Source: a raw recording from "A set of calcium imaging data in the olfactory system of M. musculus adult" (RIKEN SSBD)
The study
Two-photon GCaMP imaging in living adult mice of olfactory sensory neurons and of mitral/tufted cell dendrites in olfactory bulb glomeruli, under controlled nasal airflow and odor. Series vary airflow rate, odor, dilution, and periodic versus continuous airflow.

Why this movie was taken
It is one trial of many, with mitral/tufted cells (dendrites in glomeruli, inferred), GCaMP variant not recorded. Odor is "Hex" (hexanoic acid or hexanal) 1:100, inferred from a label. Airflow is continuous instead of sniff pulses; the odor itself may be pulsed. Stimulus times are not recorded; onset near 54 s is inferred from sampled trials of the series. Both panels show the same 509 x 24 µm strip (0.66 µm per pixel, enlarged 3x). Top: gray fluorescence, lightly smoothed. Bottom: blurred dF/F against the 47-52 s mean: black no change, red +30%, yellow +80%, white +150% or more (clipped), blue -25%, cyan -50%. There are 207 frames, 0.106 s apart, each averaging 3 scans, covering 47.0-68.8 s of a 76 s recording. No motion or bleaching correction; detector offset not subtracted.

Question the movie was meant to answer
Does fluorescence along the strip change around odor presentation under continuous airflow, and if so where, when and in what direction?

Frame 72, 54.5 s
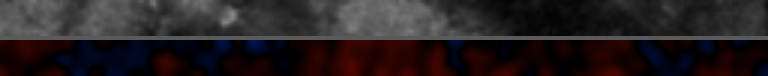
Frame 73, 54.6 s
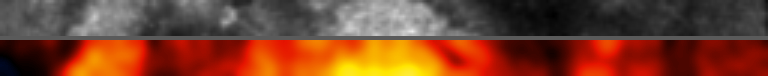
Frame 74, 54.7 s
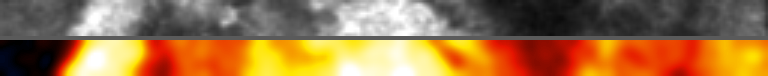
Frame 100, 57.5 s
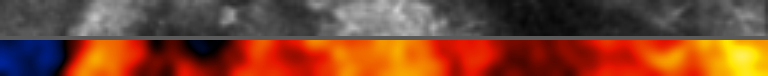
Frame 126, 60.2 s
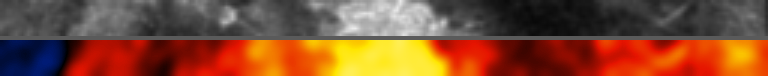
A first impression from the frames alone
The order in which glomeruli are recruited changes between the first burst and all later bursts. Frames: at 54.6 s the mid-strip (about 70%) and smaller patch (about 50%) are already strongly excited while the far end is only at about 15-25%. At 54.7 s the smaller patch is near the display limit and the far end still lags. From the second burst on the order changes: the far end peaks about 0.1 s before the mid-strip, and the smaller patch about 0.2 s after it (compare 57.5 with 57.6 s, and 60.0 with 60.2 s). The notes call the order fixed, but that holds only after the first burst. Inference: latency is reset within one cycle, probably by adaptation and inhibition delaying the smaller patch while the far end sharpens. A fixed airway delay or fixed receptor delay would not predict this. It bears on whether glomerular timing can encode odor identity across sniffs.

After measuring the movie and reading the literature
First odor pulse recruits glomeruli in different order
In two trials from what looks like one mouse olfactory bulb field, one odor-processing patch brightened almost together with its neighbour on the first odor pulse but about 0.15-0.3 seconds after it on all nine later pulses, while another patch drifted from slightly late to slightly early.

What could not be tested comes first: there is no blank trial, odor monitor, sensory-axon or glutamate signal, second concentration or unaveraged scan. This report therefore establishes a timing change in two trials of what looks like one field, not its cause.

Tufts of mitral/tufted cells in three parts of this strip respond to odor in bursts 0.594 s apart. The first reader claimed that the order differs between the first burst and the rest. With one half-rise measure it does. The smaller patch rises within 15-30 ms of the mid-strip glomerulus on both first bursts, too close to rank at this frame rate. It is then 144-281 ms late on 18 of 18 later bursts. The far end follows mid by 87 and 51 ms on the two first bursts, leads it on 17 of 18 later ones, and on 14 of 14 from burst 4. The patch switches in one cycle; the far end advances over two or three. The reader placed both at the second burst, which is too early for the far end.

Frame averaging gives errors of at most 8 ms in simulation, and display gamma does not matter. Calcium tails move half-rise by at most about 40 ms. Motion is below half a display pixel in usable windows. Saturated pixels were excluded. A fixed linear filter predicts a patch undershoot near -190% after odor; about -15% is seen. Indicator nonlinearity could still contribute to the far lag, and a physically different first pulse is possible.

The likeliest reading is history dependence: a large early patch response to the first pulse, then a smaller late one after adaptation or inhibition. The patch already lagged before odor in the periodic trial, so burst 1 may be the exception. Three results limit this. Patch latency does not reliably follow its amplitude after burst 1 (Spearman -0.20 and -0.60, neither significant). The far end gets earlier, and in the periodic trial does so while shrinking (+0.68, p 0.04), the reverse of adaptation delay. And patch phase is known only modulo one cycle, so a rebound or end-of-pulse response cannot be told from a delayed one. The reader's mechanism is therefore only partly supported.

The kind of effect is known: M/T responses weaken and are delayed after the first sniff, by about 4-24 ms (PMC4672005). What remains is a larger shift that rearranges order between glomeruli, counted here in three ROIs and two trials. The likely source paper (Iwata et al. 2017) could not be read, and its Figure 8/S8 may plot these traces.

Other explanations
1. Noise, low baseline, mixed onset/peak metrics: excluded by one metric, 18 of 18 patch bursts and sub-block SD 2-13 ms on bursts 1-2. <2%.

2. Display, averaging or excerpting. Each frame averages 3 scans; simulated half-rise error from this is 2 ms mean, 8 ms worst for isolated pulses. Without undoing gamma, and in the dF/F panel read as brightness, the far-mid result is the same. It cannot make a 150-250 ms shift; it does blur the 15-30 ms patch-mid order on burst 1. <3%.

3. Overlapping calcium tails: linear simulation moves half-rise by at most about 40 ms. <5%. It can shift peak times, so the reader's peak comparison is partly affected.

4. Indicator nonlinearity from low calcium: could explain part of the far lag on burst 1, which is smaller (51 vs 87 ms) in the trial with ongoing pre-odor activity. 25% for the far part, 3% for the patch.

5. First pulse physically different (valve transient, flow, concentration): mid timing argues against a mistimed onset; a stronger first pulse or mechanical transient acting on the patch is not excluded. 15-20%.

6. Late patch burst is a response to the end of the pulse or rebound from inhibition, not a delayed onset response: not separable here because phase is modulo one cycle. About 20%, overlapping the best explanation.

7. Two cell groups in the patch, the early one silenced: no spatial separation seen between sub-blocks, not excluded. 15-20%, overlapping.

8. Motion or focus: at most 0.4-0.5 display px in usable windows; one registration window failed in the periodic movie. <2%.

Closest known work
Nearest opened: PMC4672005, Sirotin et al. 2015. M/T sniff-locked odor responses in awake mice change abruptly after the first sniff, mimicking a lower concentration; adaptation lowers amplitude and delays excitatory responses (median 4 ms; 15-24 ms for sharp ones). Same: sudden loss of amplitude with added latency after sniff 1. Different: spikes, awake, far smaller shifts, no glomerular order, no gradual advance. Left as new: the size (140-280 ms) and the resulting change of order, in one apparent field.

PMC8059884 (opened), Moran et al. 2021: glutamate imaging on M/T dendrites; successive inhalations give facilitating, adapting and suppressive changes that differ by glomerulus. Latency differences in awake mice were 'consistent across repeated inhalations', which differs from this case. No first-cycle order switch in the passages read.

PMC3610170 (opened), Patterson et al. 2013: M/T glomerular calcium modelled with sniff-triggered averages whose amplitude varies with sniff number, summed over sniffs.

PMC6397952 (opened): history-dependent M/T responses to concentration steps.

PMC6597857 (search abstract only). PMC7406285 (Eiting & Wachowiak 2020): close by title, not in the open collection.

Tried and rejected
- Onset/peak mixing as the cause: one half-rise metric, effect remains.
- ROI-specific search window as the cause: repeated without one. A fixed one-cycle window failed for some patch bursts by wrapping to the previous cycle; its amplitude-latency correlations were contaminated by this and are discarded in favour of a check.
- Calcium tails: rejected by simulation.
- Fixed linear filter: rejected by the missing undershoot.
- Frame averaging and gamma: tested.
- Saturation: clipped pixels excluded.
- Motion; one 73 px shift in the periodic left window treated as a registration failure.
- Dark gap between mid and far: per-burst timing too variable to interpret.
- Latency set by response amplitude: not supported in the main trial.

